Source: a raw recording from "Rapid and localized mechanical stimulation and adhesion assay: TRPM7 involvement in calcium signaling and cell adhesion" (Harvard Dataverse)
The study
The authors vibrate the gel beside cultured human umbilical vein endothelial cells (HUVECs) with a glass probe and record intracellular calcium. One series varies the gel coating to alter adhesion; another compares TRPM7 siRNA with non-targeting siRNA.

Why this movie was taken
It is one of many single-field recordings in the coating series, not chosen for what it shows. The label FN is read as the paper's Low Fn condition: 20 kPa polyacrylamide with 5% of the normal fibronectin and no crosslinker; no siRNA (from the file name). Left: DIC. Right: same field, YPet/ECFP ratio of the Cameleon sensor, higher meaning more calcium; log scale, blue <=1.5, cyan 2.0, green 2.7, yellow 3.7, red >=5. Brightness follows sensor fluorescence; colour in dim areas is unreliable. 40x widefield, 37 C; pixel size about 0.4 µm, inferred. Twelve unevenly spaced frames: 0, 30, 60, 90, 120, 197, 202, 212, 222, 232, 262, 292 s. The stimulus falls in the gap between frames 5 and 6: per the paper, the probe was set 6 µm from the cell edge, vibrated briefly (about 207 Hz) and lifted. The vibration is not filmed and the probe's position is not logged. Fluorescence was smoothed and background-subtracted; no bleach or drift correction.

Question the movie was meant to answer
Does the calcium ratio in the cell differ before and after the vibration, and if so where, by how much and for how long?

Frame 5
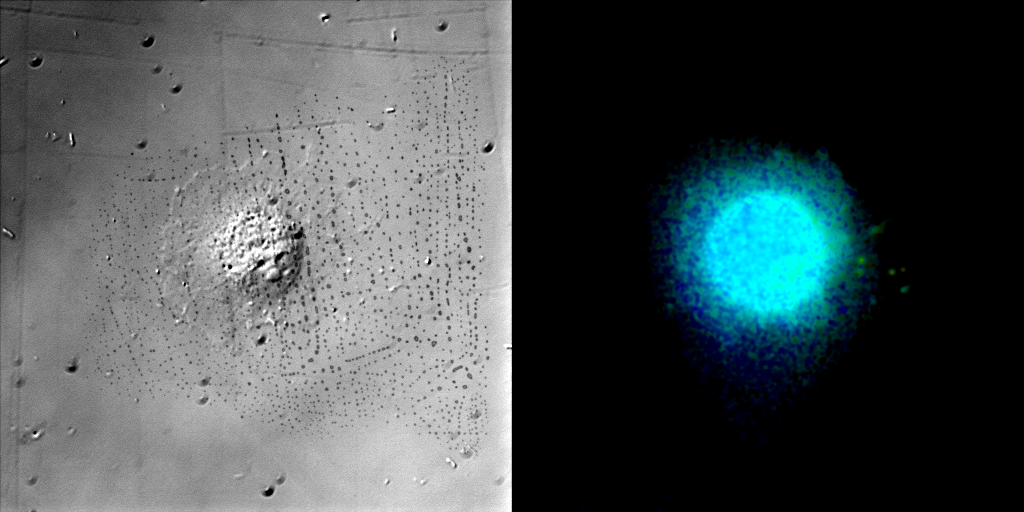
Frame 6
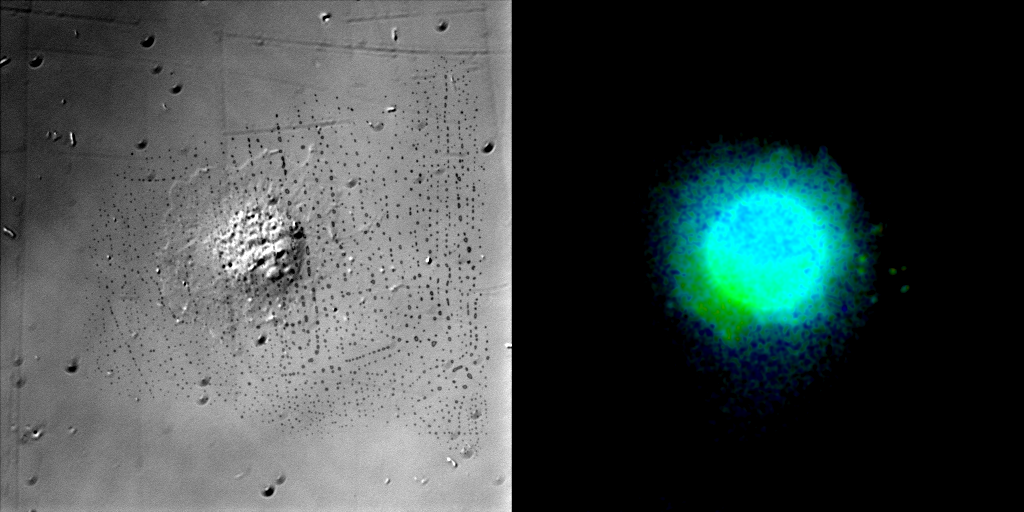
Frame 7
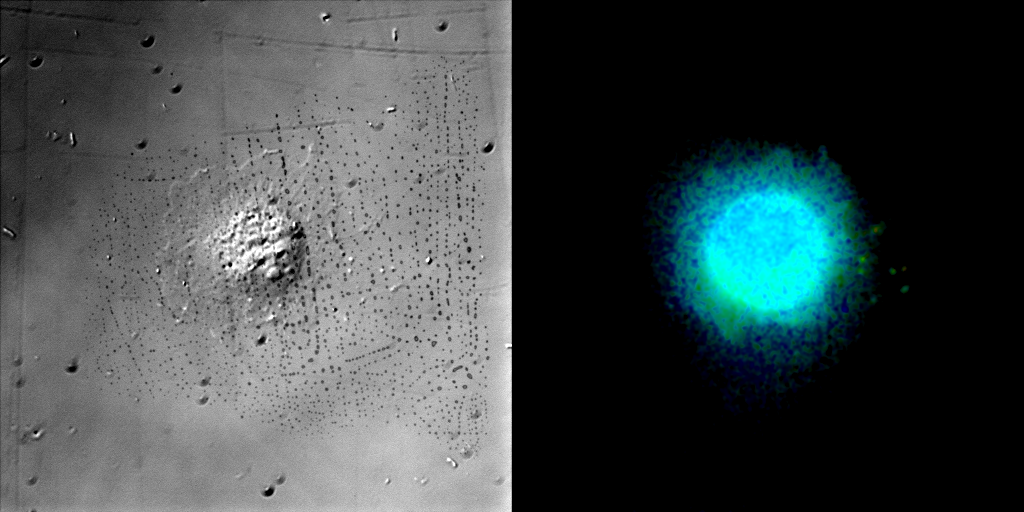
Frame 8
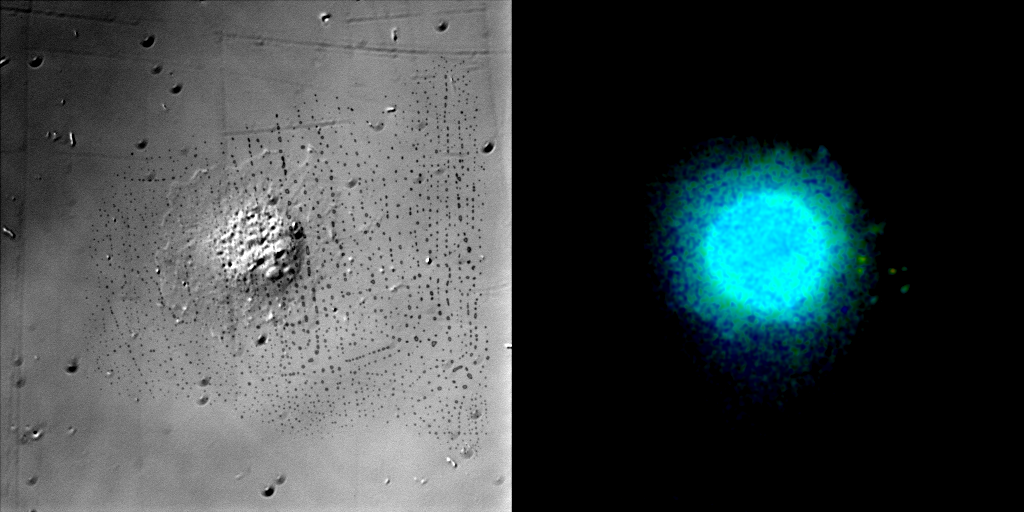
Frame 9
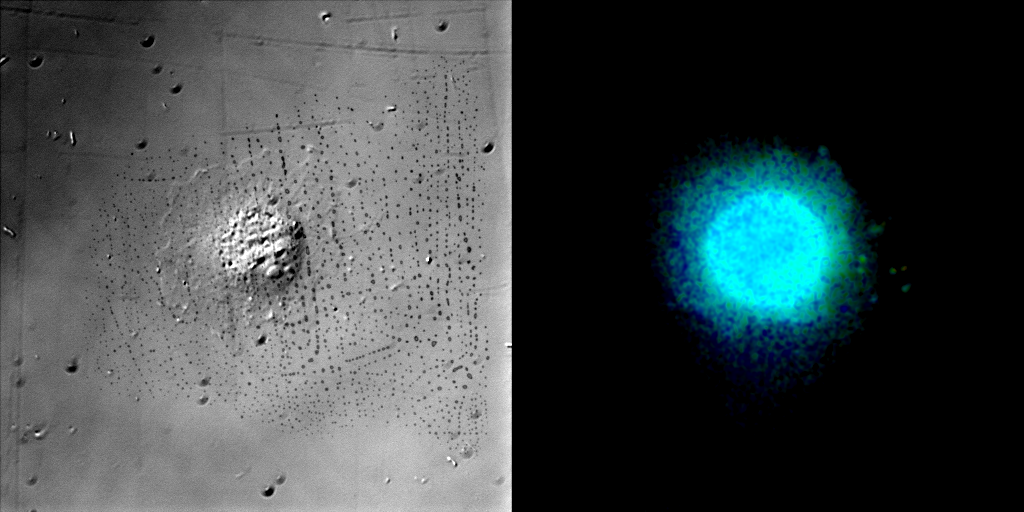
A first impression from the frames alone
After the vibration the cell carries a one-sided calcium elevation that fades in place without becoming a wave. Seen: in the first post-stimulus view, the flank ratio has gone from about 1.9 to 2.5 and the adjoining body edge from 2.0 to 2.3. The opposite half stays near 2.0. About four-fifths of the excess is gone within 15 s of schedule time. Established: endothelial IP3 receptors can turn a local rise into a regenerative wave, and buffers and pumps limit spread. Inference: this is either subthreshold local influx through force-opened channels or the remnant of a wider transient. If local, a poorly coupled cell may turn vibration into a confined signal instead of a cell-wide one. The 120-197 s gap hides onset and peak.

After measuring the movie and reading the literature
Local calcium rise after gel vibration, already published
In the first image after the gel beside this blood-vessel cell was shaken, calcium was raised in one flank only and faded there within about 25 seconds, a local response of the kind the authors already describe as typical of this method.

What could not be tested comes first: the probe's side, the calcium source and a sham control. There is no drug, no calcium-free medium, no logged position and no unstimulated movie, so cause and mechanism are inferred.

What is seen, in one cell: five baseline frames are quiet. In the first image after the pause a lower-left flank patch has risen from 1.83-1.88 to 2.35, while the mirrored region stays at baseline. The change is almost four times the largest baseline fluctuation. About 14-21% of the excess remains at 15 s and none at 35 s. Its width is 39 px, then 40, then about 31; the same fit finds obvious spread in another cell, from 54 to 86 px, so the lack of spread here counts. Drift, paired edges and colour clipping do not explain it. The observation stands, for frames 6 onward only. The 77 s gap hides onset and peak.

The best account is a local response where the substrate was strained, cleared in place without cell-wide amplification. Large focal patches appear in 3 of 6 cells just after stimulation and in 1 of 30 earlier frames; frames within a cell are not independent. That one earlier patch, in a fully coated cell, shows that unprovoked local rises exist. Two points count against too simple a reading. The fully coated cell's patch shrank back to 41 px as it faded, so this compact patch could be the remnant of a wider one; I give that about 20%. And in the 2011 paper a stretch-channel blocker, as well as store and PLC inhibitors, left mostly local responses, so a local shape does not identify influx.

The idea that weak coupling makes the signal confined is not supported by these few cells. Far/near is 0.06 here, 0.25 in the other responding Low Fn cell and 0.01 in the fully coated cell. In pixels this patch is the narrowest, but the cell is smaller and the response weaker. The remaining three movies show a small near-uniform rise, a weak rim and essentially nothing.

The source paper already reports the phenomenon: in most cases a transient near the probe tip, weaker farther away, with Fig 3 described that way and the measuring region placed beside the probe. It also reports weaker responses on Low Fn. The 2011 paper names the class 'local response'. Only this cell's width and decay are added, which is little. Real, but ordinary for this assay.

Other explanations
1. Remnant of a transient that had been wider during the gap: about 20%. For: 77 s unfilmed; this cell's decay is fast; the fully coated cell's patch shrank from 86 back to 41 px while fading, so a compact patch can be a retracting one; NOTREAT C1 shows a small near-uniform rise. Against: far side at baseline in frame 6; imaging is said to resume immediately; two other cells were still spreading in frames 6-8. 2. Spontaneous local transient: about 7%. For: one unprovoked edge patch in NORMAL C1, frame 1 (3.36, then 2.56, 2.44), i.e. 1 of 30 pre-stimulus frames, 1 of 6 cells. Against: none in this cell's five baseline frames; enrichment after stimulation. 3. Mechanical leak or direct probe contact: about 2%; no tear seen, full recovery. 4. Optical or processing artefact: about 1%. Widefield projection blurs height and adds out-of-focus haze, and smoothing (1.5 px) and background subtraction are applied, but neither would create a 39 px patch that appears in one frame and decays; the sparse frames and 77 s gap could hide onset, peak and any earlier spread.

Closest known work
Nearest: PMC4422584 (opened; source): same cells, sensor and stimulus, near-probe transient reported as typical; left as new only this one cell's width and decay figures. PMC3203865 (opened; same lab, 2011): HUVEC, Cameleon, horizontal gel vibration; local responses in 20% and global in 80% of controls; thapsigargin, U73122, ML-7 and Gd3+ give mostly local, EGTA mostly none; differs in full coating and deeper horizontal probe. PMC6685976 (opened): localized Piezo1 Ca2+ flickers near force-producing adhesions; self-generated force, smaller and faster, other cells. PMC6692577 (abstract only): local TRPV4 influx and IP3-receptor spread in artery endothelium; drug-evoked.

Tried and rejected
Rejected: registration or focus artefact; noise (baseline maximum 0.105, against 0.386); spread after frame 6 (width fit with bootstrap, checked on a cell where spread is visible); poor coupling as the cause of confinement. Dropped from my first draft: that the fully coated cell is 'at least as confined' without qualification. This holds as far/near across the cell, not in pixels, and up to 70% of its near disc is clipped at the top of the colour scale, so its near amplitude is underestimated. No probe mark found in DIC. NOTREAT C8 and FN C2 not counted as repeats. FN C1 width fits hit a bound and are only indicative. Searches on topic returned the source and its 2011 predecessor.

